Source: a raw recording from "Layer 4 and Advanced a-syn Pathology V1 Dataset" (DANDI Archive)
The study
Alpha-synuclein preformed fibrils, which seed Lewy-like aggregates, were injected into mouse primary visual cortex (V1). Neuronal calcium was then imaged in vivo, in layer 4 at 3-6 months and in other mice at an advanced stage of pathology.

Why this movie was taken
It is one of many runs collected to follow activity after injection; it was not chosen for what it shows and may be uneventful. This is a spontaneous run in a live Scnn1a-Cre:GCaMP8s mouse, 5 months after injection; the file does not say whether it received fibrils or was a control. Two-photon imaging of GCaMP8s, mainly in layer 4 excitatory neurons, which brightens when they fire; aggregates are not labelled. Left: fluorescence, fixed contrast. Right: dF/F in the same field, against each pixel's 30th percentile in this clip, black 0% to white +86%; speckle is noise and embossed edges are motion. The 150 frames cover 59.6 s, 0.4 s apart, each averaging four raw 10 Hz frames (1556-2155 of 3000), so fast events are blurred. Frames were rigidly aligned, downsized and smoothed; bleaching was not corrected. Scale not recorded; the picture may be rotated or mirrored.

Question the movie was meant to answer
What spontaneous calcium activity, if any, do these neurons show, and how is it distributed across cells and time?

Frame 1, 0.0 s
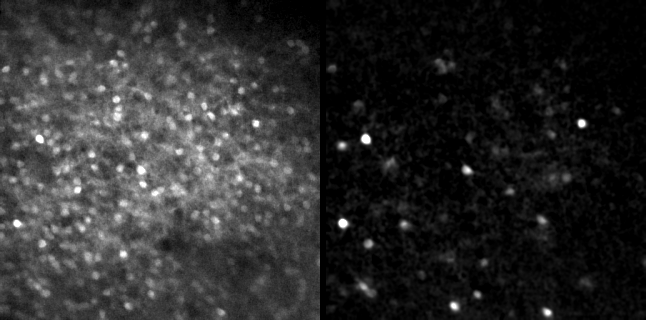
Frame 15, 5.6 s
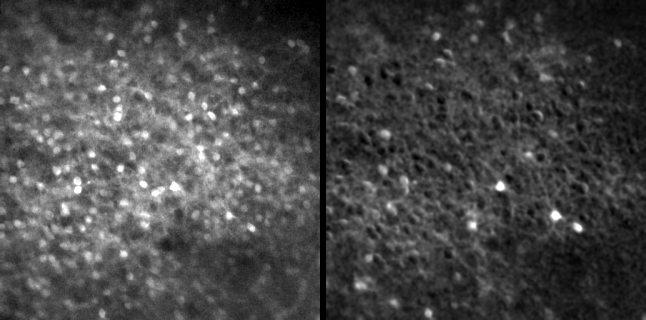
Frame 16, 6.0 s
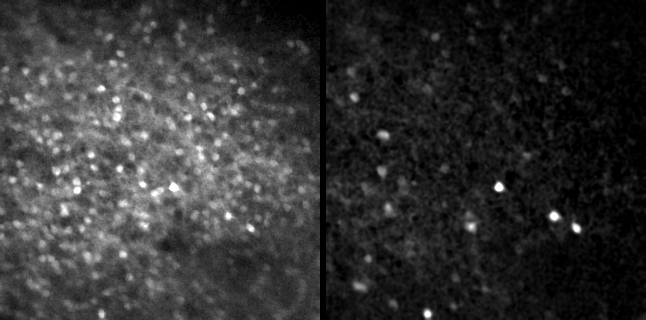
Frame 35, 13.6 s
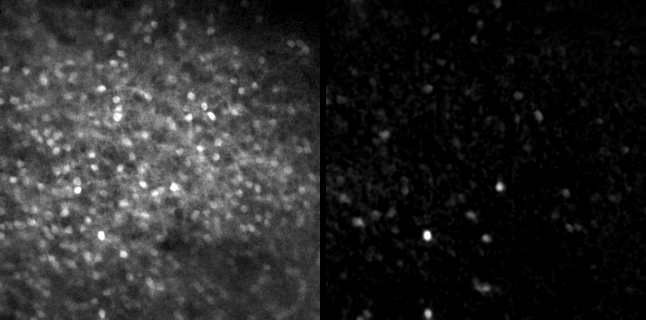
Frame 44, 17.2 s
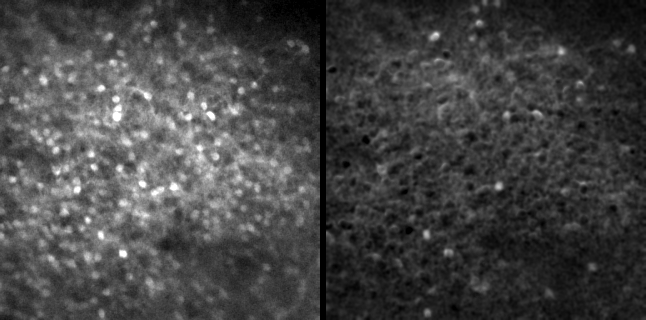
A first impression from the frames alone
Most of one scattered layer 4 group returns after about 54 s, with its strongest member again the strongest. Frames: the constellation at 0.0 s reappears at 54.4-55.6 s (frames 137-140), nine of the 13 cells by the notes. The left-sided soma is among the brightest both times, and a diffuse patch beside it also returns. Most of these cells are quiet in between, apart from a partial showing near 30.8 s. Inference: this fits a coactive ensemble with shared input. A few highly excitable cells that coincide twice could also produce it, and one repeat cannot decide between them. The clip starts mid-event, so the first onset is unseen.

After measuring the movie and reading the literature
Same scattered brain cells light up twice
In one clip from a mouse's visual cortex, up to 11 of 14 scattered nerve cells that were lit at the start were lit together again about 55 seconds later, far more overlap than chance gives, as known groups of co-firing neurons do.

Not testable here: whether the group returns in the other 2,400 raw frames, what drives it, and whether fibrils matter. What follows concerns one pair of events in one movie.

When this clip opens, 14 scattered somata in mouse V1, in a line labelling mainly layer 4 excitatory neurons, are bright and fading. From 54.8 to 58.0 s, 10-11 of those 14 are bright together again; 12 of 14 pass 0.25 dF/F at some point in the late event. One clearly fails to return.

Busy cells alone do not account for it. At a 0.3 threshold 9 cells are shared by the two events, where shuffles keeping each cell's event count and each event's size average 2.1 and reach at most 6. Matching cells on their activity in the seven other events, including the one at 31 s, gives a mean of 1.8 and a maximum of 6; the result holds over four thresholds and four neuropil settings. Weaker variants remain: with other windows, or without 15 clipped cells, the null at threshold 0.2 just reached the observed overlap, p about 0.0015. A shift test over all lags gave p 0.16, which I attribute to wrap-around.

Motion or focus contributes perhaps a little. Quiet cells resemble each other mildly in the two periods (r 0.44). Removing their shared components cuts the overlap from 9 to 6 at 0.3, still above the matched null's maximum of 3. Late onsets are also staggered over about 3.6 s, which a focus jump would not give. Frame averaging blurs timing but cannot create the same distant set twice.

Two parts of the first reading fail. The left soma cannot be called strongest, since it is clipped in both panels. And the group is not silent in between: 10 of 14 join near 31 s, inside an event of about 87 cells.

The best account is an ordinary recurring cortical ensemble; shared input or state is inferred. This field does not appear in the mouse's other runs, and a positive control shows that it would have been found. Repeats of some set pass at both thresholds in only 1 of 4 other movies, so no difference between animals is claimed.

The record reports no ensembles and no source paper was found. Recurring spontaneous ensembles in layer 2/3 of mouse visual cortex are known (PMC8376248). What is left as new is a single example in a mainly layer 4 line: a new case of a known kind.

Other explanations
1. Excitable cells coinciding twice: about 7%. Against: held-out matched null, overlap 9 against mean 1.8, maximum 6 at 0.3. For: few events per cell, so rates are poorly estimated; in two weaker variants at 0.2 the null's maximum equalled the observed overlap (p 0.0015 and 0.0014).
2. Focus or position returning to the same state: about 6%. For: 115 very quiet cells show a mild likeness between the two periods (r 0.44), 188 quiet cells show 0.46, and one of their main components sits about 1 SD the same way both times. Removing three such components lowers the overlap from 12 to 7 at 0.2 and from 9 to 6 at 0.3, nearly erases (151,294) and weakens (216,221); they may carry real state signal too. Against: the remaining overlap still exceeds the matched null (maxima 5 and 3, p 0.0002); quiet cells vary about 6% (SD); late half-rises are staggered over about 3.6 s.
3. Processing artefact: about 2%. Averaging four frames blurs fast events but cannot make distant cells repeat; neuropil drift is about 1%; no neuropil subtraction gives the same result. Clipping defeats the strength claim only.
4. Synuclein effect: not testable; injection status not stored.

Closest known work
PMC8376248 (passages opened), the nearest: Long-term stability of cortical ensembles. Same: mouse visual cortex, two-photon calcium imaging, spontaneous coactive sets recurring above shuffles, compared by Jaccard overlap. Differs: layer 2/3, GCaMP6, 5-min sessions across weeks, many repeats, no fibrils. Overlap here (Jaccard 0.36-0.64) exceeds its 1/3 cut, but that cut was for ensembles across days. What is left as new: one example in a line labelling mainly layer 4.
PMC8643497 (passages opened): striatal fibrils, layer 2/3 of somatosensory cortex at nine months; more spontaneous activity, higher pairwise correlation during whisking, none when stationary. Differs in region, layer, timing and measure.
PMC6737089 (abstract opening only): layers 4 and 2/3 of auditory cortex analysed as avalanches; different area and measure.
PMC9197391 (abstract opening only): excitability in ensemble formation, bears on rival 1; slices, layer 2/3.

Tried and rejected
Circular-shift max-statistic over all lags of 20 s or more gave p 0.16, a result against the claim. I set it aside because wrapping makes the null's first and last frames neighbours: null values above 0.6 lay only at lags 144-147. With circular distance of at least 20 s the null maximum was 0.53 against 0.85, but that null made all five movies significant since it destroys all synchrony, so the swap and held-out nulls are relied on. The real peak lag is about 141 frames, so a pair of this lag cannot be tested by shifts within one clip. Members are not spatially clustered: median spacing 138 px, random 154 (114-199). Focus was tested and reduces the overlap without removing it. Cross-session matching failed; its positive control worked. The raw 3,000 frames, running and pupil data, and injection labels are unavailable.

